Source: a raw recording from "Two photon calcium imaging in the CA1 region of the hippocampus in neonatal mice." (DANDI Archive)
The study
The authors image hippocampal CA1 by two-photon microscopy in unanaesthetised, head-fixed mouse pups 5 to 12 days old, usually recording spontaneous movements too. They ask how pyramidal cell and interneuron activity relates to the pup's own movements, and whether this changes with age.

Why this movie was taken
It is one of many recordings of spontaneous activity, not chosen for what it shows; no stimulus is listed. GAD-Cre pup, postnatal day 5, upper part of the pyramidal cell layer. One grey panel: GCaMP6s, virally expressed in pyramidal cells and interneurons, brighter when calcium rises. The tdTomato channel identifying interneurons is not shown, so the two types cannot be told apart by label. Excerpt of 59.36 s, 168 frames, about 0.36 s apart, each averaging 3 raw frames; brief events are blurred. 1 µm per pixel (nominal). Motion-corrected by the authors, lightly smoothed, fixed contrast; movements can still shift the focal plane. Scored events: twitches (limbs or tail) at 7.8-8.1, 14.2-14.3, 23.8, 27.2-27.8, 46.5, 47.0 and 53.0 s; left forelimb movements at 17.6, 19.7, 21.2 s; startle at 57.0 s; REM sleep until 57.3 s, awake at 57.3 s, wake-sleep transition at 58.3 s, REM sleep again at 59.3 s.

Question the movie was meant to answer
Which cells show calcium rises, when, and do these bear any relation in time to the pup's movements?

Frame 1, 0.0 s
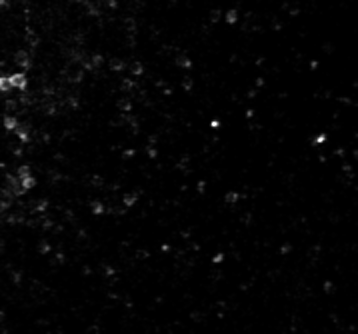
This is a patch of newborn CA1, where glutamatergic pyramidal cells are packed in a layer and GABAergic interneurons are scattered among them. Both express GCaMP6s, which brightens when spikes open voltage-gated calcium channels and dims over roughly a second or more, so each flash reports a burst rather than single spikes. At postnatal day 5 the circuit is still being wired. In other work, CA1 at this age is mostly quiet between synchronous bursts, such as early sharp waves, which often follow twitches, probably because sensory feedback from the moving limb reaches hippocampus through entorhinal cortex. The recording asks whether these cells fire together after the pup's own movements.

The pup is in REM sleep, and the first scored twitch is almost 8 s away. The network looks sparsely active or at rest: most somata are faint rings, because the indicator fills cytoplasm and is largely excluded from the nucleus. Two touching somata are much brighter, with nuclei still dark, and a few compact spots are brighter still. One frame cannot separate calcium rises from high expression or chronically loaded, unhealthy cells; only change over time will. The denser labelling on one side probably reflects uneven viral expression or a tilted layer.

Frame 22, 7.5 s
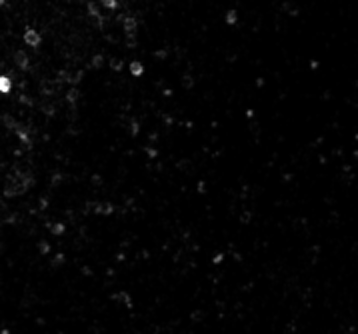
Individual CA1 neurons, and at times small groups, are firing while the pup lies in REM sleep with no scored movement, so this activity needs no overt twitch to start it. Of the touching pair, one soma brightens at 0.4 and again at 2.1 s, falls to a third by 4.6 s and climbs again at 5.3 s, so its lasting brightness comes from repeated bursts. Its neighbour dims, then re-brightens at 2.1 and 4.3 s. Their brightness therefore reflects separate calcium dynamics, not just expression.

At 0.4-0.7, 2.1-2.5 and 5.7-6.0 s about 20 scattered cells brighten nearly together, with a slight rise in neuropil that is strongest near 6 s. These are loose, partial coincidences, perhaps shared synaptic drive, with most of the layer uninvolved. Between them, a profile with several radiating processes flashes at 4.3 s and fades over about a second, probably one neuron's burst spreading into its dendrites. One ring-shaped soma flares at 5.3 s and falls to about a quarter by 7.1 s. The two brightest compact spots faded, which argues against chronic loading; other spots stayed nearly steady, so their state remains unresolved. This is the baseline for judging the first twitch, at 7.8 s.

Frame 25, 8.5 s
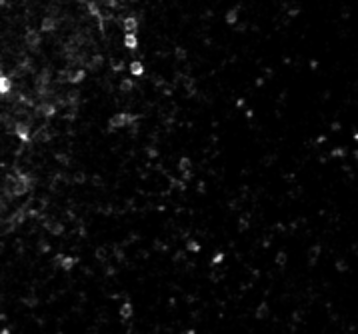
A twitch-associated network event is now recruiting CA1 neurons across the field, unlike the loose, partial coincidences before. The layer is still near baseline at 7.8 s, as the twitch begins. By 8.2 s several somata and the surrounding neuropil are brightening, and by 8.5 s many more have joined, including one of two adjacent ring-shaped cells, which becomes very bright. Fine neurites also stand out, so calcium is probably rising in dendrites and axons as well as cell bodies.

This order fits sensory feedback from the moving limb driving a shared synaptic burst, although one twitch cannot exclude a common motor and hippocampal trigger. GCaMP6s rises slowly, so spiking probably began before the brightness shows it. Recruitment is selective: one soma was already rising before the twitch, and another ring-shaped cell dims. A ring-shaped cell with a side process appears by 8.5 s; the process alone does not tell a pyramidal cell from an interneuron. Slight focal movement could contribute to individual appearances or losses, but hardly to the staged, widespread rise.

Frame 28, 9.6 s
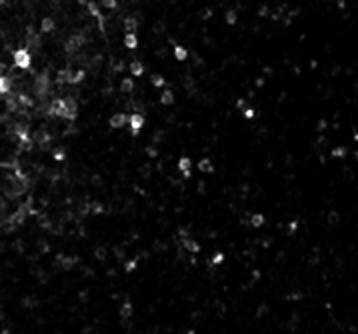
The CA1 response outlasts the twitch, with new neurons joining about a second after it ended at 8.1 s while some early responders decline. A soma with a thin process, two somata near it and a compact profile elsewhere light up by 8.9 s. Another ring-shaped cell follows at 9.2 s, and by 9.6 s a very bright soma with several radiating processes has appeared within one frame. Its steady neighbours make a focal shift unlikely, so it probably fired a strong burst; its multipolar shape suggests an interneuron but does not prove it.

One of the adjacent ring-shaped cells, the brighter at 8.5 s, keeps its calcium, while another early responder dims. This staggering is too long for indicator rise time alone, so probably the feedback opens a window of raised excitability in which recurrent or GABAergic input recruits cells at different delays; some may simply be firing spontaneously.

Beside the ring-shaped cell with the side process, a second soma has brightened from 8.9 s to 9.6 s while the first holds nearly steady, so even touching neighbours fire at different delays.

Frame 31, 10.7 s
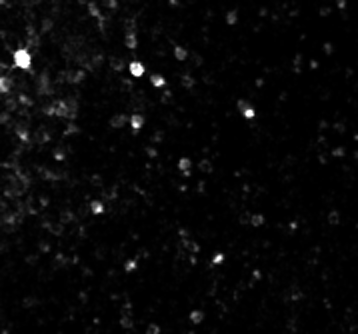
The twitch-linked population response is now winding down, while a few neurons still fire on their own schedules. Calcium falls over the whole second in many cells recruited earlier, including the soma with the thin process and several ring-shaped cells, and the neuropil dims too. This gradual, shared decline is what calcium clearance and GCaMP6s unbinding would produce once the common drive has stopped.

The multipolar cell goes the other way. It brightens further by 10.0 s, hiding its nucleus, and stays at the display ceiling with its processes visible, so it probably kept firing after 9.6 s, although slow clearance could prolong the plateau.

Other neurons join one at a time: one builds up from 10.0 to 10.3 s, another rises at 10.3 s, and its already-active neighbour jumps at 10.7 s, probably with a fresh burst. Local synaptic input could link these two neighbours, but coincidence is as likely. More than two seconds after the twitch, such isolated onsets look more like spontaneous firing than direct sensory feedback.

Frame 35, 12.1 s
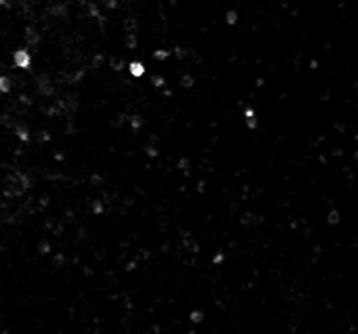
The CA1 network is returning to its sparse resting state. With no movement scored since the twitch, most recruited somata and the neuropil keep dimming smoothly, as expected when bursting has stopped and calcium is being cleared. A few cells holding steady argue against a focal shift.

The multipolar cell now joins the decline. It is still saturated at 11.0 s, but its darker nucleus re-emerges from 11.4 s and its processes fade, so its strong firing has probably ended. Another very bright soma stays at the display ceiling, which could hide a slow fall; continued firing or slow clearance would both fit.

Single neurons still switch on against this trend. One soma brightens at 11.0 s and fades within a second, like a brief burst. Another appears that same frame beside a persistently bright compact profile and stays lit, while a third builds up from 11.4 to 12.1 s. Their separate timing suggests spontaneous firing or local input rather than a renewed shared drive.

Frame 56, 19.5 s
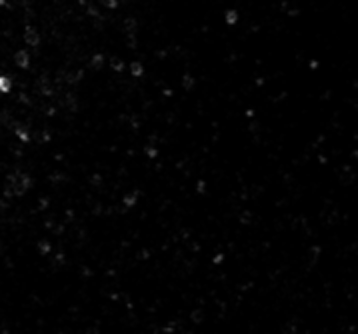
CA1 does not repeat its first-twitch response, so a twitch does not reliably trigger a network-wide burst. By 13.5 s, before the 14.2 s twitch, several separated cells are already active: a ring-shaped soma, two compact profiles and a triangular soma with a process. This could be a small spontaneous ensemble, or coincidence; it cannot be feedback from that twitch. Most are fading by 14.6 s, but the triangular soma re-brightens slightly then, perhaps with a second burst.

After the twitch about 15 cells brighten between 14.6 and 15.6 s, against about 75 after the first twitch. They lie mostly in the dense region, where neuropil also rises modestly. This is probably a weak, selective response, perhaps because the movement was smaller or the network less excitable, though chance firing also fits. In other work only about a third of somatosensory stimuli evoke a hippocampal early sharp wave in anaesthetised rat pups (PMC10217913), so failures are expected.

Activity then subsides, and no broad recruitment is visible at 18.5 s or 19.5 s after the 17.6 s forelimb movement. Only one soma clearly bucks the trend, brightening toward 19.5 s. The two brightest somata dim and regain dark nuclei, showing that their high calcium was reversible rather than chronic loading.

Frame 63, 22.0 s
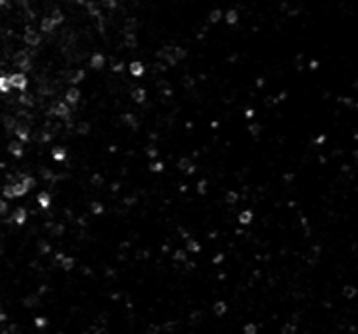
CA1 mounts a second broad, staggered activation, this time after the forelimb movement at 21.2 s. The 19.7 s movement is accompanied by much less: by 19.9 s one soma becomes intensely bright, with processes extending from opposite sides, and a compact profile also brightens. That soma probably fired a strong burst; its shape hints at an interneuron but does not establish one. It is already fading by 21.3 s as others rise, so it does not simply follow the population.

A few cells brighten at 20.6 and 21.0 s, before the second movement. About 15 rise in the 21.3 s frame and most of the rest by 21.7 and 22.0 s, when neuropil also brightens clearly, so about 50 cells are recruited within a second. Each frame averages about a third of a second, so the 21.3 s cells may have fired somewhat after 21.2 s. In other work the hippocampal response peaks about 0.19 s after a somatosensory stimulus in rat pups (PMC10217913), so limb feedback fits most of this event. The few earlier cells may be firing on their own or mark a small buildup, and a shared motor-hippocampal trigger remains possible.

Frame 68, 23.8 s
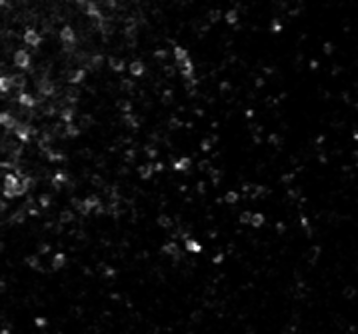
CA1 lets its forelimb-associated activation decay, then starts another broad one before the 23.8 s twitch. Until 22.7 s most active somata dim together, as expected when firing has slowed and calcium is being cleared. At 23.1 s new cells light up, including a soma well apart from the dense region and part of a cluster of touching cells. By 23.5 s recruitment is widespread and neuropil is brightening. By 23.8 s a previously faint soma has become intensely bright, and an elongated profile, perhaps adjoining cells or a soma with a dendrite, stands out.

Because this starts about 0.7 s before the scored twitch, feedback from that twitch cannot have started it. It favours a spontaneous network burst or a shared motor-hippocampal trigger, though an unscored movement or late feedback from 21.2 s remains possible. Many participants differ from those bright at 22.0 s, so a different subset is probably being recruited; a focal shift could exaggerate that turnover, but several bright cells and compact profiles stay in place.

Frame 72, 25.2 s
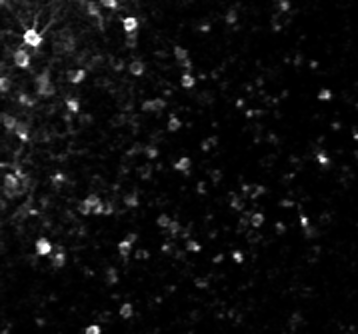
CA1 keeps recruiting after the 23.8 s twitch, but the active set changes: some cells bright at the twitch fade as more take over, and the number active climbs to 25.2 s. By 24.5 s a ring-shaped soma that was only moderately active reaches the display ceiling and its radiating processes light up, so it probably fired a strong burst. Its multipolar shape again hints at an interneuron. A second ring-shaped cell climbs from faint at 24.2 s to very bright by 24.5 s, and at 24.9 s another intense soma and several separated cells join. More become strong only at 25.2 s. Meanwhile the intense soma of 23.8 s and the elongated profile dim, as expected when their firing slows, but the neuropil keeps brightening, so shared synaptic drive is probably still strong.

Onsets spread over 0.4 to 1.4 s after the twitch resemble the late recruitment at 8.9 to 9.6 s. Sensory feedback may therefore add a second phase to a burst that began earlier, although spread through local circuits would fit too. Several other cells stay in place at similar brightness, so a focal shift cannot explain the turnover.

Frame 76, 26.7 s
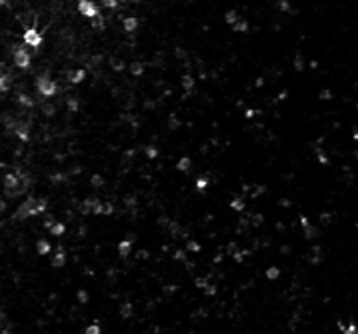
CA1's burst around the 23.8 s twitch is subsiding, but new neurons begin firing before the next scored twitch at 27.2 s. Many somata and the neuropil dim steadily from 25.2 s, as expected when shared drive stops and calcium is cleared. The multipolar cell stays near the display ceiling, so continued firing or slow clearance could both be holding it there.

Against this decline, a soma near the edge of the dense region builds up from 25.6 s, and a ring-shaped cell in the sparser region appears then and strengthens by 26.3 s. By 26.7 s a small soma has jumped to intense brightness, a ring-shaped cell near the multipolar one has risen sharply, and another soma, faint at 26.3 s, has brightened beside a fading neighbour. Stable neighbours argue against a focal shift.

These last onsets precede the twitch by about half a second, so its feedback cannot explain them. They may be spontaneous or the start of another pre-twitch buildup, but neuropil is not yet brightening broadly as it did by 23.5 s.

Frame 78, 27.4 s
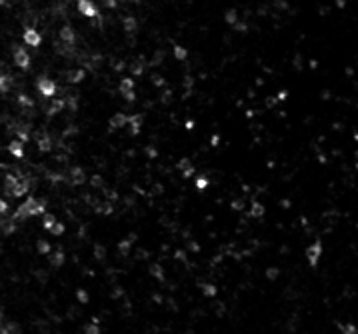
CA1 now enters another broad activation around the 27.2 s twitch, making the onsets at 26.7 s look more like the start of a buildup. By 27.0 s a soma in the dense region is bright, one of a touching pair has flared and a group of adjoining cells has emerged. By 27.4 s the group is clearer, and a soma with a thin process, a spindle-shaped cell and more scattered cells have joined, with modest neuropil brightening in the dense region.

Recruitment thus seems to begin just before the twitch, as at 23.8 s, which again favours a network burst or shared motor-hippocampal trigger. The lead is shorter here, though, and frame averaging blurs it; sensory feedback could contribute to the 27.4 s joiners.

The multipolar cell dims and its processes fade, so its strong firing has probably ended, while several earlier participants also decline. A slight focal shift could exaggerate this turnover, but the small soma active at 26.7 s stays intense and in place.

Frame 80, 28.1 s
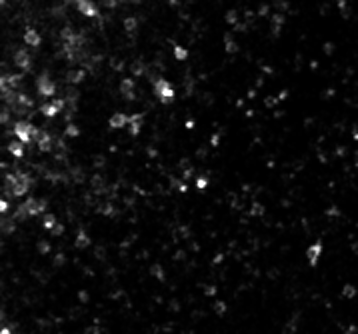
CA1 keeps recruiting cells through the 27.2-27.8 s twitch and just after it, so the activation that began before the movement now has a second wave. By 27.7 s, two somata faint at 27.4 s have become intense, one at the dense region's margin and one inside it. The spindle-shaped cell also brightens, then eases slightly. By 28.1 s another dense-region soma flares, a neighbour strengthens, and the soma with a thin process rises further. A cell with a single tapering process, shaped like a pyramidal neuron, emerges more weakly.

These onsets, about 0.5 to 0.9 s after movement began, resemble the late recruitment after 23.8 s. Limb feedback arriving during an ongoing burst would explain them, but so would local synaptic spread.

Meanwhile the group of adjoining cells and several ring-shaped somata dim, probably as their firing slows. The faint rings newly visible in the sparser region could partly reflect a focal shift, but the strong flares among stable cells indicate calcium rises.

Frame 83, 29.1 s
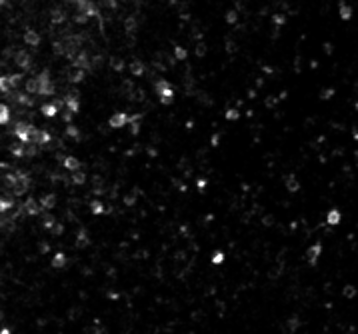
CA1 neurons keep being recruited after the twitch ended at 27.8 s, while many earlier responders begin to recover. A soma at the margin of the dense region and another far from it light up by 28.4 s. By 28.8 s several separated cells have joined, and two in the dense region, one ring-shaped, strengthen further by 29.1 s.

Two cells in the sparser region build up over successive frames: a compact profile reaches the display ceiling by 28.8 s, and a barely visible cell becomes an intense ring by 29.1 s. Such slow climbs suggest repeated firing rather than one brief burst, and the stable neighbours argue against a focal shift.

The soma with a thin process and the spindle-shaped cell dim, and about two-thirds of the cells active at 28.1 s have fallen by almost a third or more at 29.1 s. Neuropil in the dense region, however, stays near its peak, so some shared synaptic input probably persists. The late, scattered recruitment resembles that at 8.9 to 9.6 s; prolonged excitability after limb feedback, local synaptic spread or spontaneous firing could explain it.

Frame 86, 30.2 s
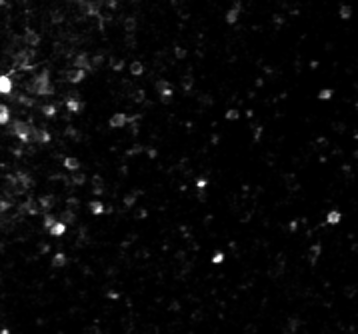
CA1's activation around the 27.2-27.8 s twitch is now winding down, with a few neurons still bursting individually. Across the layer, including the soma with a thin process and several sparse-region rings, calcium falls gradually and the neuropil darkens, as expected when common drive has stopped and calcium is being cleared. The ring-shaped cell and compact profile that climbed by 29.1 s stay bright, so their firing or slow clearance outlasts the shared event.

Against this trend, a soma at the edge of the dense region strengthens at 29.5 s and saturates by 29.9 s, when its radiating processes light up too, so it probably fired a strong burst that spread calcium into its neurites. Another dense-region soma, a faint ring until 29.5 s, becomes intense by 29.9 s, and its neighbour brightens slightly. A sparse-region cell rises to a peak at 29.9 s, then eases.

About two seconds after the twitch ended, these onsets more likely reflect spontaneous firing or lingering local drive than direct limb feedback, much like the isolated onsets at 10.0-10.7 s.

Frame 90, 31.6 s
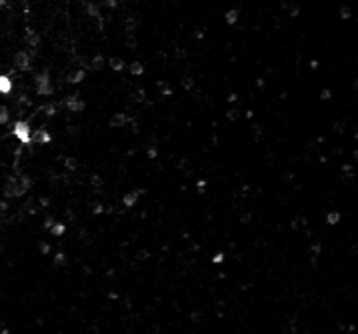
CA1 is settling back to sparse activity about three to four seconds after the last twitch, but one neuron in the dense region fires a strong burst of its own. Its soma is dim at 30.2 s apart from a bright spot at its lower margin. It rises by 30.9 s, saturates by 31.3 s and remains bright at 31.6 s. Several thin processes light up with it, one already faintly at 30.9 s, so calcium is probably rising in its neurites through back-propagating spikes. The multipolar shape could suit an interneuron, but pyramidal dendrites remain possible.

Most other somata and the neuropil keep dimming, so this burst does not accompany a new network event. A second soma with a short process builds up modestly from 30.6 to 31.3 s. With no movement scored nearby, spontaneous firing or local input is likelier than limb feedback. The saturated soma at the edge of the dense region stays at the display ceiling while its processes fade, so its firing has probably eased, with slower clearance in the cell body.

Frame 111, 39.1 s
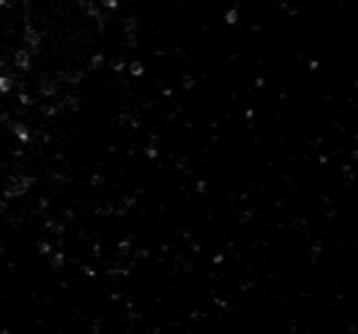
CA1 falls back to sparse, uncoordinated firing during a stretch with no scored movement, and by 39.1 s, about 11 s after the last twitch, it is nearly silent. The multipolar neuron stays saturated at 32.7 s, but by 34.1 s its processes have gone and its soma is dimming, so its burst has ended. The spot at its lower margin, present before the burst, persists and may be thicker cytoplasm or an overlapping structure. The saturated soma at the dense region's edge recovers its dark nucleus, so its high calcium was also reversible.

A few neurons still fire: by 32.7 s two sparse-region neighbours and a compact profile flare, while another soma brightens and saturates by 34.1 s. By 35.5 s a dense-region soma, a ring-shaped cell and the adjoining group rise modestly, perhaps a small ensemble. All then decay.

Without movement, neurons thus fire singly or in small groups, but no broad activation is evident. This supports a temporal link between broad events and movement, without showing which drives which.

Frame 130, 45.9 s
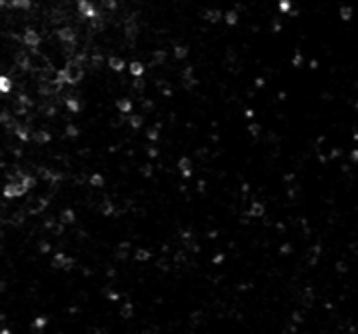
CA1 launches another broad activation from near-silence, and it builds for about two seconds before the 46.5 s twitch. Until 42.7 s the layer stays quiet, apart from one dense-region soma that flares at 40.2 s and fades within a second. At 43.4 s a profile with radiating processes lights up there, as it did at 4.3 s, then dims and re-brightens at 45.1 s; it is probably one neuron whose bursts spread into its dendrites, of unclear cell type. By 43.7 s a compact profile brightens. From 44.4 s several separated cells flare and the adjoining group begins a rise, while one cell near the lower margin soon dims. Recruitment then speeds up, with about 20 cells joining per frame from 45.1 s, and by 45.9 s many somata across the field and the neuropil are active together.

With no movement scored for over 17 s, limb feedback is an unlikely trigger. As at 23.5 s, this favours a spontaneous network burst or a shared motor-hippocampal drive, though unscored movement remains possible. A focal shift may reveal some faint rings, but landmarks stay in place while known cells brighten.

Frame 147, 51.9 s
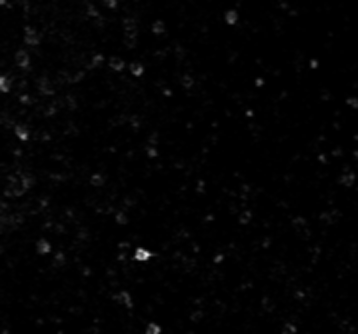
CA1's burst, begun well before the 46.5 s twitch, recruits cells fastest just as that twitch occurs, peaks across the paired twitches at 46.5 and 47.0 s, then subsides. By 46.9 s new somata join and the dense region's neuropil brightens, while the radiating profile and several early participants dim. Four neighbouring compact profiles light up together and fade together, perhaps neurites of one neuron; a twitch-related focal shift could help reveal them, but their gradual fading suggests calcium clearance.

From 47.3 s, just after the second twitch, one of two adjacent ring-shaped cells saturates while its neighbour stays faint, and at 48.0 s a soma with a thin process flares. These later onsets again fit limb feedback joining an ongoing burst, or local spread.

Most somata and neuropil then decay, but between 49.1 and 50.8 s about 20 scattered cells, mostly outside the dense region, still switch on at different times, probably spontaneously. The soma with the process dims, then flares again at 51.5 s in a nearly silent layer. It probably fired a second burst, about 1.5 s before the next scored twitch and without broad recruitment so far.

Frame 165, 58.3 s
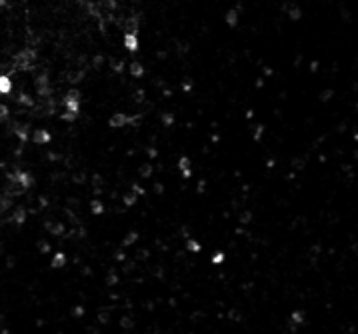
CA1 is recruited twice here, and both times the broad rise follows the scored movement, although it is smaller than in the earlier bursts. At the 53.0 s twitch the layer is almost quiet: the soma with the process is fading, and only a few cells, including two rings, have brightened. New cells join within the next frame, and by 54.0 s about 28 across the field and dense-region neuropil are active, against 75 or more around 9.6 and 46.9 s. By 55.1 s others saturate, including a dense-region soma and one of a touching pair, while some early responders fade. Unlike 23.5 and 45.9 s, there is little prior buildup, which fits limb feedback better, though a common trigger remains possible.

Calcium declines through 57.2 s, just after the startle, then between 57.6 and 58.3 s about 30 cells and neuropil brighten. An edge soma, partly recovered, saturates again with a fine process visible, so it probably fired a second burst; a ring-shaped cell shows a forked process. Startle feedback or an arousal signal from the brief waking could drive this. A small tissue shift after the startle may reveal some profiles, but known cells re-brighten in place.

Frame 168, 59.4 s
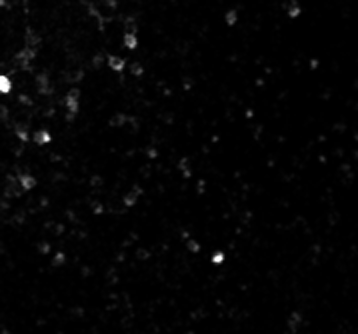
CA1's activation after the startle is already subsiding as the pup passes back from its brief waking into REM sleep, scored at 59.3 s. From 58.3 s calcium falls steadily in scattered somata and much of the neuropil, including the ring-shaped cell with the forked process, as expected once a brief shared drive has stopped. The edge soma and one compact profile stay saturated, which could hide a slow fall.

Two neurons go the other way. One far from the dense region strengthens at 58.6 s and holds. A dense-region ring, modest until 59.0 s, flares at 59.4 s with short processes visible, beside a dimming neighbour, so it probably fired its own burst about 2.4 s after the startle, as stragglers did after earlier twitches.

Over the excerpt, cells switch on about twice as often in the second or so after a movement as chance alignment predicts, with no average excess before it, so limb feedback probably contributes. It cannot explain everything: two broad events start before their twitches and the 14.2 s twitch evokes little, so spontaneous network bursts or a shared motor-hippocampal drive probably act too.

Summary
This newborn CA1 patch alternates between sparse firing by single neurons or small groups and broad activations in which somata and neuropil raise calcium together. Broad events occur around the movements at 7.8, 21.2, 23.8, 27.2, 46.5-47.0, 53.0 and 57.0 s. They differ in size: about 75 to 100 of some 250 active sites are bright together at 9.6, 25.2, 28.1 and 46.9 s, but only about 40 at 22.0 s and about 30 after 53.0 and 57.0 s. Each is staggered, with some cells rising up to two seconds after others, and calcium then falls as firing stops and it is cleared. The active set changes within and between events, and a few neurons burst alone, such as the multipolar cell at 31 s in a quietening layer. The layer is nearly silent at 39.1 s, about 11 s after the last scored movement. In other work, limb feedback reaches infant hippocampus and triggers synchronous bursts (PMC10217913). Here, the rises after 7.8 and 53.0 s fit that best, while those building from 23.1 and 44.4 s precede their twitches, so a spontaneous network burst or shared motor-hippocampal drive probably also acts.

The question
The movie answers this partly. Scattered cells throughout the field show calcium rises, including ring-shaped and multipolar somata, but pyramidal cells and interneurons cannot be told apart. On average activity follows movement: in about 1.4 s from movement onset, cells switch on at about twice the rate expected by chance alignment, with no excess in the 1.4 s before. Two other postnatal day 5 recordings, one from this pup, show the same average order. Individual events vary: the rise follows movement at 8.2-8.5, 21.3-22.0, 53.3-54.0 and 57.6-58.3 s, and begins before it at 23.1, 26.7 and 44.4 s. The twitch at 14.2 s recruits about 15 cells, and the forelimb movements at 17.6 and 19.7 s almost none. Groups of about 20 cells also rise with no scored movement (0.4, 2.1 and 5.7 s), hardly fewer than after 53.0 or 57.0 s. Few events, frame averaging, slow GCaMP6s and possible focal shifts leave cause unsettled.

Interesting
1. Broad activation precedes some twitches, by about 0.7 s at 23.8 s and by 1.4 to 2 s at 46.5 s. A common brainstem or cortical drive could start both, the network may burst by itself, or small movements went unscored. I am fairly sure of the order, not the cause. Unaveraged imaging with limb EMG, then blocking limb sensation, would test it.

2. Some neurons with radiating processes fire strongly late or alone (4.3, 9.6, 24.5, 29.9, 31 s). They may be interneurons, or pyramidal cells with calcium in their dendrites. The bursts are clear; identity is uncertain. The tdTomato channel and longer recordings would show whether such cells are GABAergic and consistently late.

3. The twitches at 14.2 and 7.8 s involve the same parts (tail, left forelimb and left hindlimb), yet the later one recruits about a fifth as many cells. Which limb moved therefore cannot explain the failure, and simple exhaustion fits poorly because broad events follow at 21 and 23 s. Movement size or gating of feedback may matter; even direct stimulation evokes hippocampal bursts in only about a third of trials in anaesthetised rat pups (PMC10217913). Confidence is low, from one failure. Relating response size to amplitude and preceding activity across many twitches would test this.

